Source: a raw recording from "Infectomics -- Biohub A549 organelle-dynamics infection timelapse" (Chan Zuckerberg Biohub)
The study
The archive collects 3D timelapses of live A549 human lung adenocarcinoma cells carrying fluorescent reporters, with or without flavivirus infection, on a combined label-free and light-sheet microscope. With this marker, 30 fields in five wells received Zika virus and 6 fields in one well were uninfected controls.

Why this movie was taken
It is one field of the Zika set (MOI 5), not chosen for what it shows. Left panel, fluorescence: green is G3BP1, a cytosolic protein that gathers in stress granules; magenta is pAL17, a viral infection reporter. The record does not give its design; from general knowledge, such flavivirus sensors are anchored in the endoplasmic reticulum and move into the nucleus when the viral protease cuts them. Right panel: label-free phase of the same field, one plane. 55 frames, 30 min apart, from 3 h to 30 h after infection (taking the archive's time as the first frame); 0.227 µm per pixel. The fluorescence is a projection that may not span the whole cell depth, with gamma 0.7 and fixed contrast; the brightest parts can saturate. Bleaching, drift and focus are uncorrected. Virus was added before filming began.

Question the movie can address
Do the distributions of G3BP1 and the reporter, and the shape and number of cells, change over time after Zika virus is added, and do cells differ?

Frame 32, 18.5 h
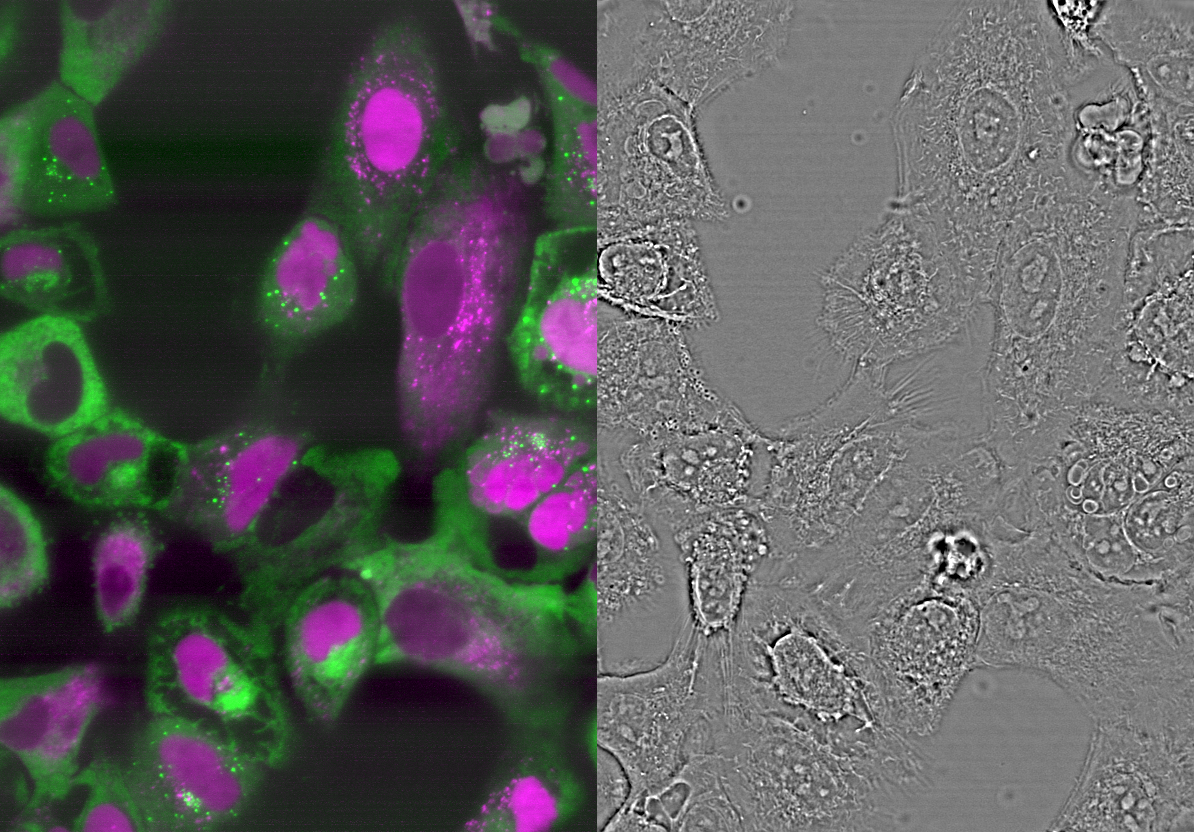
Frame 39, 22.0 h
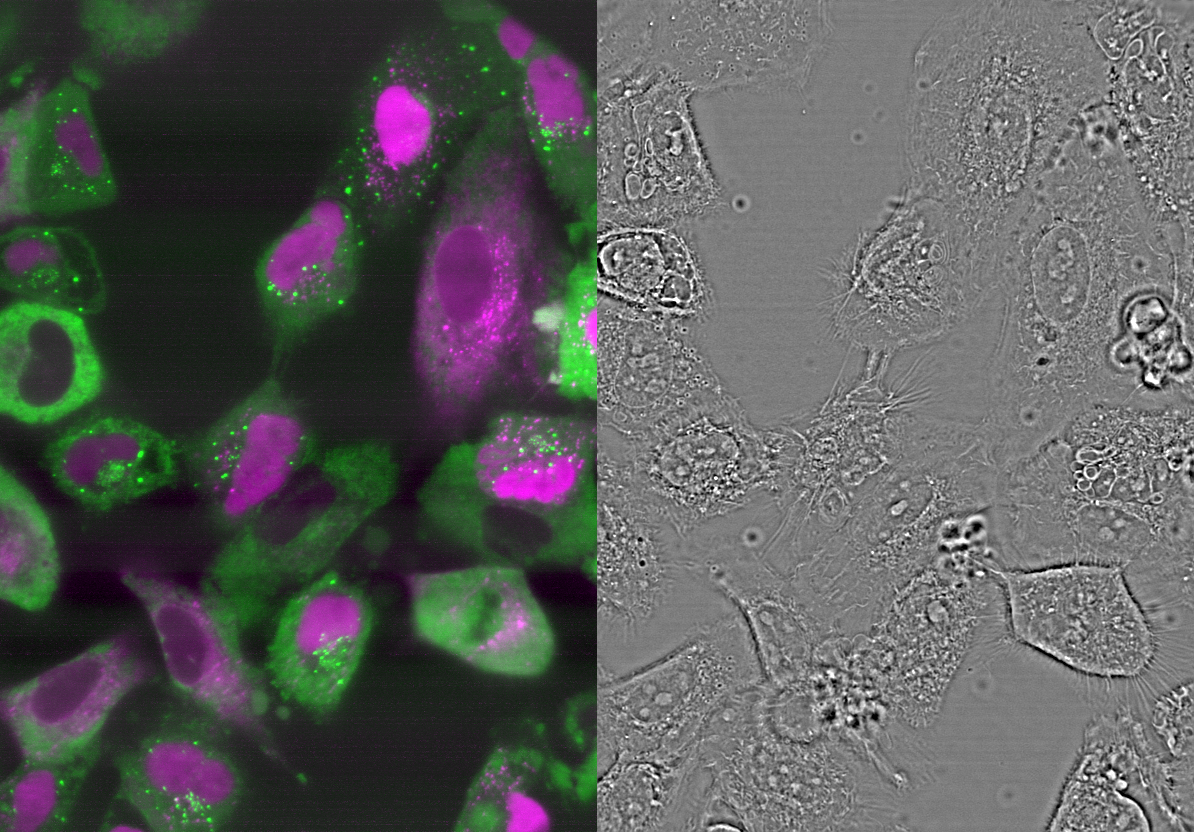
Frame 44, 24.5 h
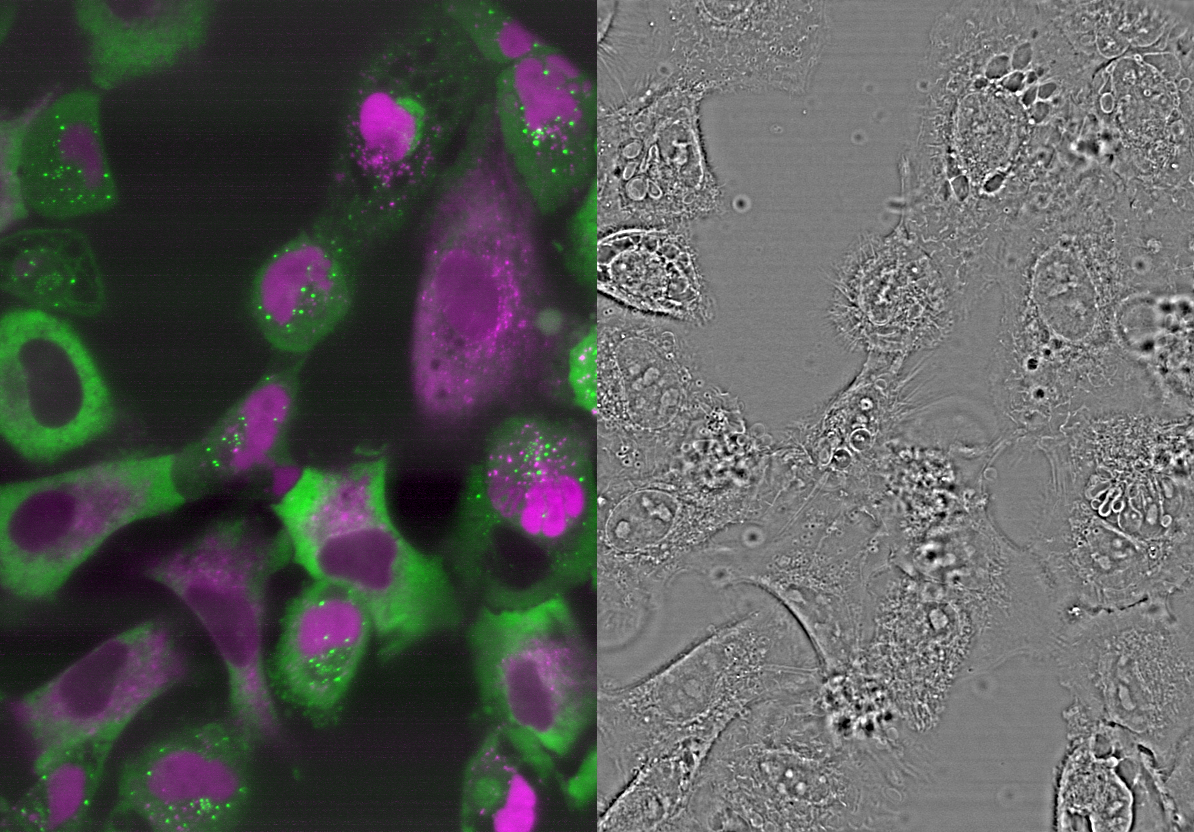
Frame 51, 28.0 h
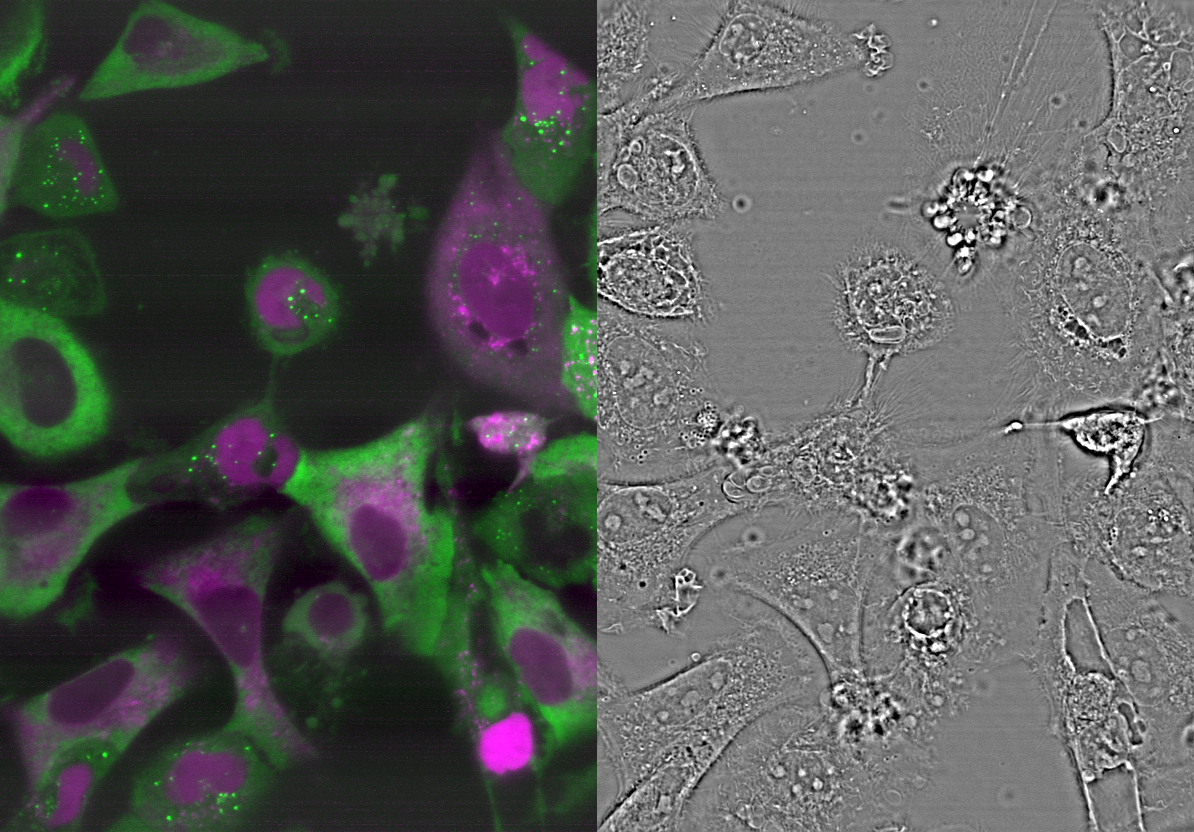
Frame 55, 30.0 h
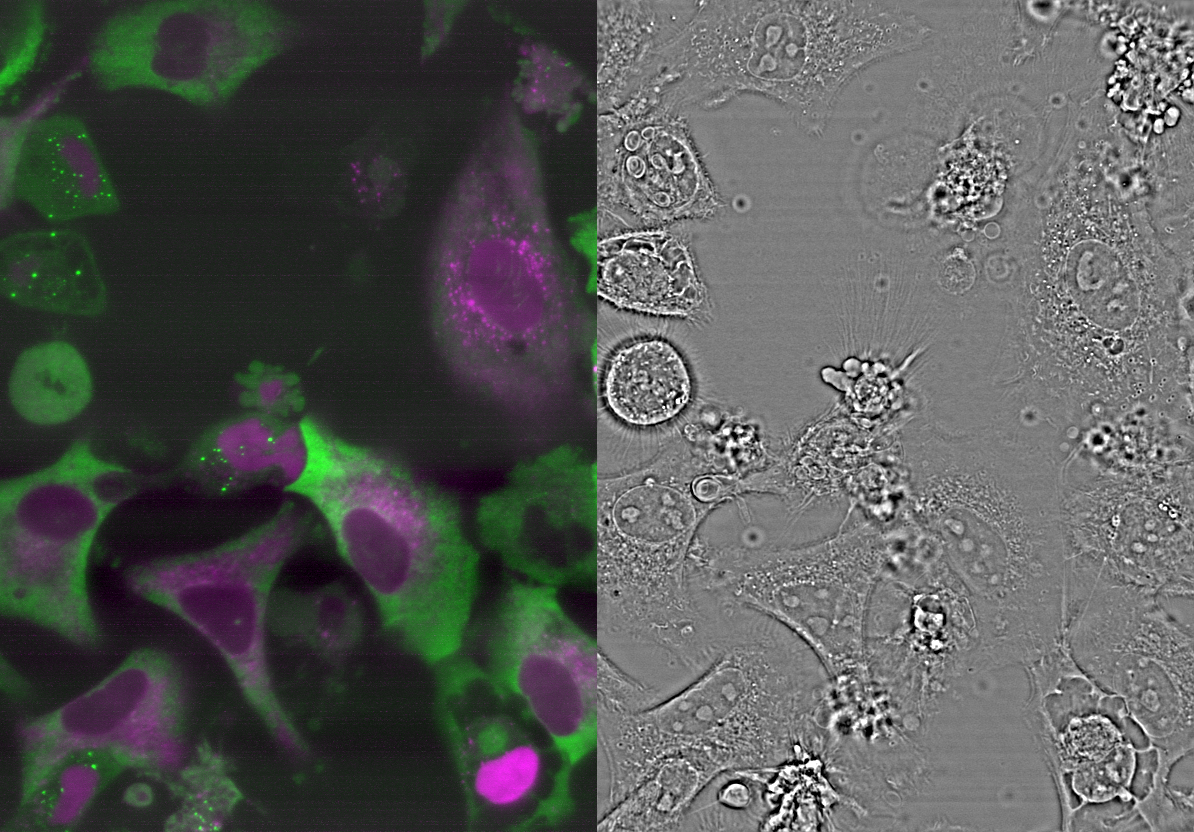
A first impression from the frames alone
The two foci-forming cells without reporter gain appear to be sisters from a low-reporter mother. Seen: the two cells that form foci without nuclear pAL17 gain (20.5 h and about 23.0 h) seem to trace back to the two daughters of the filmed 4.5-5.0 h division, whose mother had almost no pAL17. One clears its foci by 21.5 h and collapses by 23.0 h; the other clears them by 30.0 h and stays spread. Inference: absence of cleavage may simply reflect too little reporter, so these may be infected cells the sensor cannot score rather than bystanders. It also gives a filmed sister pair responding about 2.5 h apart, around 15-18 h after birth, with opposite fates.

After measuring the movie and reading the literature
Dim infection-sensor sisters form brief granules, then diverge
Two sister cells with little infection sensor each briefly formed G3BP1 granules about 2.5 hours apart and only one was still alive at 30 hours; two equally dim cells in another well did show a faint sensor signal, so low sensor hides infection rather than always preventing its detection.

Two things are missing: no viral antigen was imaged, so infection of these cells is inferred; and nuclear gain was not plotted against starting reporter for all cells, as tracking was not reliable enough.

Zika-infected A549 cells can be scored by movement of pAL17 into the nucleus, but cells carry very different amounts of it. The first reader thought two dark-nucleus cells that formed G3BP1 granules were sisters with too little reporter to score.

The lineage is right for this one pair. The mother rounds at 4.5 h, two daughters lie side by side at 5.0 h, and both can be followed. Both form brief granules. A has about 20 at 20.5-21.0 h and breaks up by 23.0 h. B has about 15 at 23.0-23.5 h, perhaps a second rise at 27.0-28.5 h, almost none by 29.5 h, and is still spread at 30 h.

B shows no lasting nuclear gain. For A it is uncertain. A faint nuclear disc appears in boosted red around its granules, the nucleus rising from 57 to 89 while cytoplasm goes from about 43 to 48 and gap from 26 to 36. Against this, the same nucleus read 87-97 early in the film, its contrast was as high at 11.5-12.0 h, and its green level also drifts up. The fluorescence is a projection that may not span the cell, with gamma and a background that steps at frame 30, so haze or focus could make such a small rise. It is less likely to make foci that appear and vanish in one cell while neighbours stay unchanged.

C5_0008 gives the better test. Two cells start at least as dim as this mother and look nearly dark at normal display; boosted red shows plain nuclear discs in 2 of 2, reaching about +80 and +50 over cytoplasm. One has granules from 12.5 h. A dim control cell shows no disc, though its numbers are noisy. This meets the first reader's own refuter: low reporter makes infection hard to see, not impossible to score.

Over 5 dim cells in infected fields, 4 form foci; of those, 1 has clear nuclear gain, 1 is uncertain and 2 have none (B, and a giant cell in B5_0001). These two may have almost no reporter or may be bystanders, as known for feline calicivirus (PMC8976915). One pair, watched to 30 h, cannot show shared timing or fate decisions.

No paper accompanies the record, and my searches found no report of sister pairs followed for granules in flavivirus infection. Unclipped red intensities, and staining for NS3 or double-stranded RNA after granules appear, would decide B.

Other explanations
1. Bystander (paracrine) granules in uninfected cells: about 25% for the pair, about 40% for B. For: small transient foci, no gain in B, survival to 30 h, dying neighbours; precedent PMC8976915. Against: MOI 5; Q has foci with gain.
2. A's nuclear rise is haze, focus or projection depth: about 45%. For: higher values at frames 8-11, equal contrast at frames 18-19, green nuclear drift, background up 8-10 units, bright nucleus abutting A. Against: same neighbour abuts A at frames 22-34 with no disc; disc has A's nuclear outline; cytoplasm and gap rise less.
3. Green bleed into red: would brighten cytoplasm over nucleus; unlikely.
4. Light, heat or handling stress: unlikely; cells not synchronous, no granules in sampled control frames.
5. Lineage swap: unlikely; distinctive nuclei at 30 min spacing.
6. Shared sister timing: untestable with 1 pair; many cells of this field form foci.

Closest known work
Nearest opened: PMC8976915 (passages), feline calicivirus; uninfected bystander cells form small G3BP1 foci, 'paracrine granules', with faster disassembly. Same: small transient G3BP1 foci in cells scored negative. Differs: other virus, antigen staining, no lineage, no low-reporter problem. Left as new: one filmed Zika sister pair, and faint sensor signal in dim cells that normal display hides.
PMC6613768 (opened, passages): Zika and stress-granule proteins, mainly Huh7, fixed cells; differs in having no live timing or sister pairs in the passages read.
PMC9640912 (abstract only): live protease-cleaved dengue reporter in single cells; whether low expression is discussed was not read.
PMC5697845 (abstract only): NS3 sensor with nuclear translocation.
PMC8857493 (abstract only): flavivirus recruits VCP-NPL4 to dissolve stress granules.
PMC6299096 (abstract only): sister cells share fates under cisplatin; no virus.

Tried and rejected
Automatic nucleus and ring segmentation and a row-band background ratio were unreliable for ratios: rings took in bright neighbours, and the band minimum came from elsewhere; a check gave A ratios of 1.2, 1.9, 1.9, 1.3 at frames 36, 38, 39, 40, and 1.6 at frame 19. Hand patches used instead. One of A's four patches lay on Golgi puncta or a neighbour (71-124) and was set aside. B's patch overlaps a bright neighbour at frames 25-38. Low-threshold foci counts were noise-dominated, also for Q, whose foci are therefore read by eye. The control dim nucleus (-12, +16, -30, +9, +30, -18, -29, -167) is too noisy to set a floor; only the absence of a nuclear disc is used. C6_0002 cell rejected, visible reporter.

